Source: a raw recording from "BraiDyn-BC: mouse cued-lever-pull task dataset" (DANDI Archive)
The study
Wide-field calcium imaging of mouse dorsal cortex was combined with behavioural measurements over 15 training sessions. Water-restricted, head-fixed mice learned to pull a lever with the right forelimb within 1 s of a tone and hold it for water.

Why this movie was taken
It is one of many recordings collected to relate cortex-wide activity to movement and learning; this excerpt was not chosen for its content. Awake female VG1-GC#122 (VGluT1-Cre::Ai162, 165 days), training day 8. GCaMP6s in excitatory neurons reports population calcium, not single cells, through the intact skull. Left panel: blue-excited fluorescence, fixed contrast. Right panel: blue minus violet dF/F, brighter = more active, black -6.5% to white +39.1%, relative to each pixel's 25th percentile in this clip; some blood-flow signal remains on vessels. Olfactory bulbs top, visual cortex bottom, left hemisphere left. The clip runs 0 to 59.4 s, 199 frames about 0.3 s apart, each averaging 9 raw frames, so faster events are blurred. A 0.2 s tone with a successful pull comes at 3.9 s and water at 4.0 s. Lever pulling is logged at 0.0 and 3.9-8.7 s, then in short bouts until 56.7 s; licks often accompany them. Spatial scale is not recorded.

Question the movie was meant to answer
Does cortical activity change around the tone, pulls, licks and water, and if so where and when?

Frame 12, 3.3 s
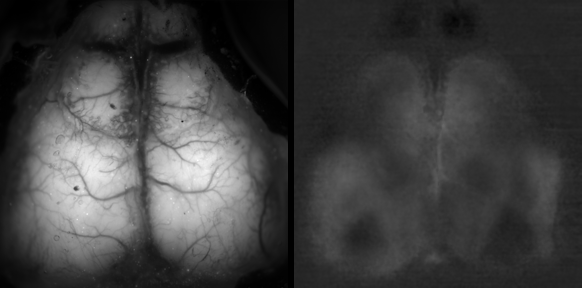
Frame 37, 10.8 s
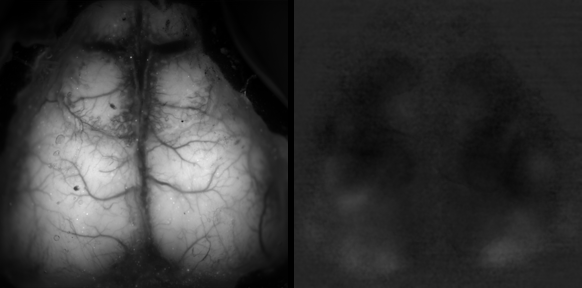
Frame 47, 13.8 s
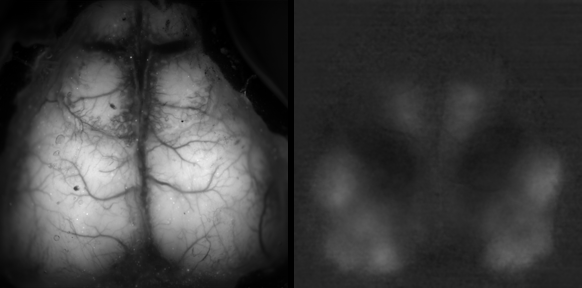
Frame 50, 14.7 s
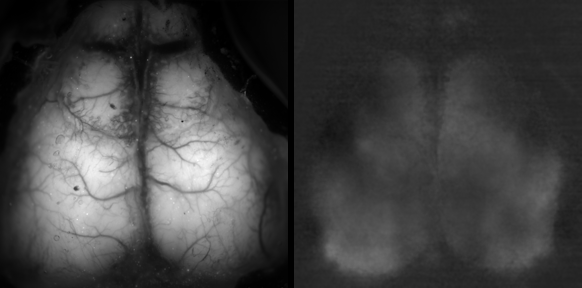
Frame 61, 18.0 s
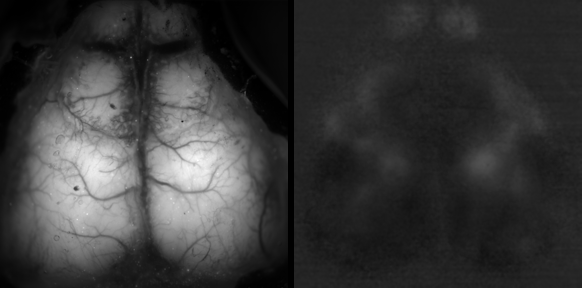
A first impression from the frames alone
Ten large, abrupt cortex-wide bursts in one minute, with no consistent tie to tone, water, licks or body movement. The frames show mean calcium jumping to about 20% within one or two frames and mostly collapsing within 0.6-0.9 s. The notes place the first and last bursts away from any pull or lick, with low body movement. Established: large, brief, widespread interictal-like events occur in some GCaMP6 lines (PMC5604087). Inference: this VGluT1-Cre::Ai162 mouse may have aberrant synchrony that could contaminate trial averages, including the tone trial (burst 1.2 s earlier). Whisking, preparation or arousal remain possible, and the varied footprints fit one stereotyped discharge poorly.

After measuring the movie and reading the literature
Brief cortex-wide flashes in one mouse's brain
In three of three recordings from one mouse, most of the cortex flashes for under a second, 17 times in all, looking like the epilepsy-like bursts known in some calcium-sensor mice; no electrical test exists, and 10 of the 17 coincide with the start of a lever movement.

The cause of these bursts cannot be tested here: there is no electrical recording, frames are 0.3 s apart, and this session has no behavioural video. What can be tested is whether the bursts exist, recur and align with logged behaviour.

They exist. Mean dF/F reaches 14.6-23.5% at all ten listed peaks, from a median of 2.8%. Nine of ten are sharp, losing at least half their rise within 0.9 s; the event at 38.4 s is slow and posterior. The uncorrected blue signal shows them, the image does not shift, and averaging could only blunt them.

They recur in this animal: 17 sharp bursts in 3 of 3 clips (9, 2 and 6). Two of three other mice show none by the same rule. The third, #51, shows two about half as large yet about as extreme for that animal. So I claim one mouse, not a line, and not that it is unique.

The reader's 'no consistent tie' is partly wrong. Ten of 17 bursts fall within 0.35 s of a pull onset, about three times chance, and this survives correction for the windows tried (p = 0.0005). But the tie is not significant in wider windows, is weak on day 11 alone, and leaves 7 bursts without a pull. Forty-one of 51 pulls have no burst; licks show no tie; body load is lower, not higher, in burst bins.

The nearest known result is PMC5604087, which I opened: epileptiform flashes in GCaMP6 mice, large, brief, bilateral and strongest antero-laterally. Fourteen of 17 bursts here are anterior-weighted. Against that reading, three day-8 bursts are posterior-weighted, day-8 footprints vary, some are lopsided, and the published events had no obvious behavioural sign. I put interictal-like synchrony at about 45%, normal movement- or arousal-linked activation at 38% and drowsy-type synchrony at 14%.

The source paper states that its animals showed no aberrant short, large calcium activity, citing a supplementary figure I could not see. These clips sit awkwardly with that sentence for one mouse but do not disprove it, since the figure's animals and criteria are unknown.

The boldest reading, that bursts jerk the forelimb and are logged as pulls, rests on 6 of 17 bursts meeting lick-free pulls; 11 of those 17 pulls have no burst. I give it 14%. The raw 30 Hz imaging with the 5 kHz lever trace, over all #122 sessions, would settle order and width. For now this is a quality-control flag: a possible new case of a known kind.

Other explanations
1. NORMAL SHARP MOVEMENT- OR AROUSAL-LINKED ACTIVATION (uncued pulls, whisking, twitch, micro-arousal), about 38%. For: 10 of 17 bursts share a pull onset; burst amplitude tends to follow load (rho 0.46, p = 0.06); cortex-wide activity often accompanies movement (established knowledge). Against: 41 of 51 pulls lack a burst, load is low in burst bins, and the largest day-10 responses during licking and pulling last 2-4.5 s. Whisking and face movement untested.

2. DROWSY-TYPE SYNCHRONY OF A HEALTHY CORTEX, about 14%. For: low load, post-burst dips, and two events in #51 with no pull (prominence 12.7 and 10.0 with SD 3.3, against up to 27.8 with SD 5.6 in #122 day 8). Tail weight of two-frame changes is also like #122's (kurtosis 5.5 against 4.9-5.4; #73 2.8, #63 2.1). Against: #122 pulls and licks every few seconds.

3. IMAGING OR PROCESSING ARTEFACT, under 3%. Averaging nine raw frames can only blunt and broaden a brief event, not create one; the 25th-percentile reference shifts each pixel's zero, so dips 'below baseline' are not interpretable as suppression, but jumps are unaffected. Blue alone shows the events; no shift. The clip was not chosen for its content, but one minute per session cannot give a reliable session rate.

4. SPIKE-WAVE DISCHARGE, unlikely: isolated events, though 7-9 Hz cannot be resolved.

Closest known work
Nearest: PMC5604087 (Steinmetz 2017), opened. Same: large (>10%), brief, bilateral, antero-lateral flashes in awake GCaMP6 mice; seen in 1 of 5 Slc17a7-Cre;Camk2a-tTA;Ai93 mice, which share this Cre driver. Differs: Ai162 is not in its table, 0 of 7 Slc17a7-Cre;Ai95 mice had events, it had LFP, and it reports no obvious behavioural manifestation. Left as new: similar-looking optical events in one VGluT1-Cre::Ai162 mouse, and a narrow coincidence with pull onsets.

PMC12307678 (source), opened: same line, opposite statement.

PMC5550430 (Rossi 2017), search opening only: drug-induced interictal events in V1 with LFP and wide-field imaging; induced and focal.

PMC13738511, opened, only about 2,000 characters available: rest activity and lever pulls; no bursts mentioned there.

Daigle 2018, the likely Ai162 reference (from memory): not available under the id tried, so earlier reports in Ai162 mice cannot be excluded.

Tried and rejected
Motion, repeated frames, clipping and violet-subtraction artefacts: rejected. Lick timing as trigger: no tie. Scaling with gross body load: load lower in burst bins, though amplitude trends with it, rho 0.46, p = 0.06. One stereotyped day-8 footprint: rejected. Frame 129 as the same kind: rejected, too slow. A claim that only #122 has such events: rejected, #51 has two smaller ones. A pull tie within each session: not shown on day 11 alone (p = 0.16) and borderline on day 8 (p = 0.057). Larger cortical rise at lick-free than licked pulls: not significant (p = 0.76); burst share by lick anywhere in the bout 5 of 10 against 5 of 41 (p = 0.017), by lick at onset 6 of 17 against 4 of 34 (p = 0.07). Contamination of the tone response: the first burst is back to 2.6-3.9% by 3.3-3.9 s, so it touches the pre-tone baseline only. My detection rules disagree at the edges: prominence above 10 with width under 1 s gives 15 events in #122 and one each in #73 and #51; rise-and-fall gives 17, 0 and 2.

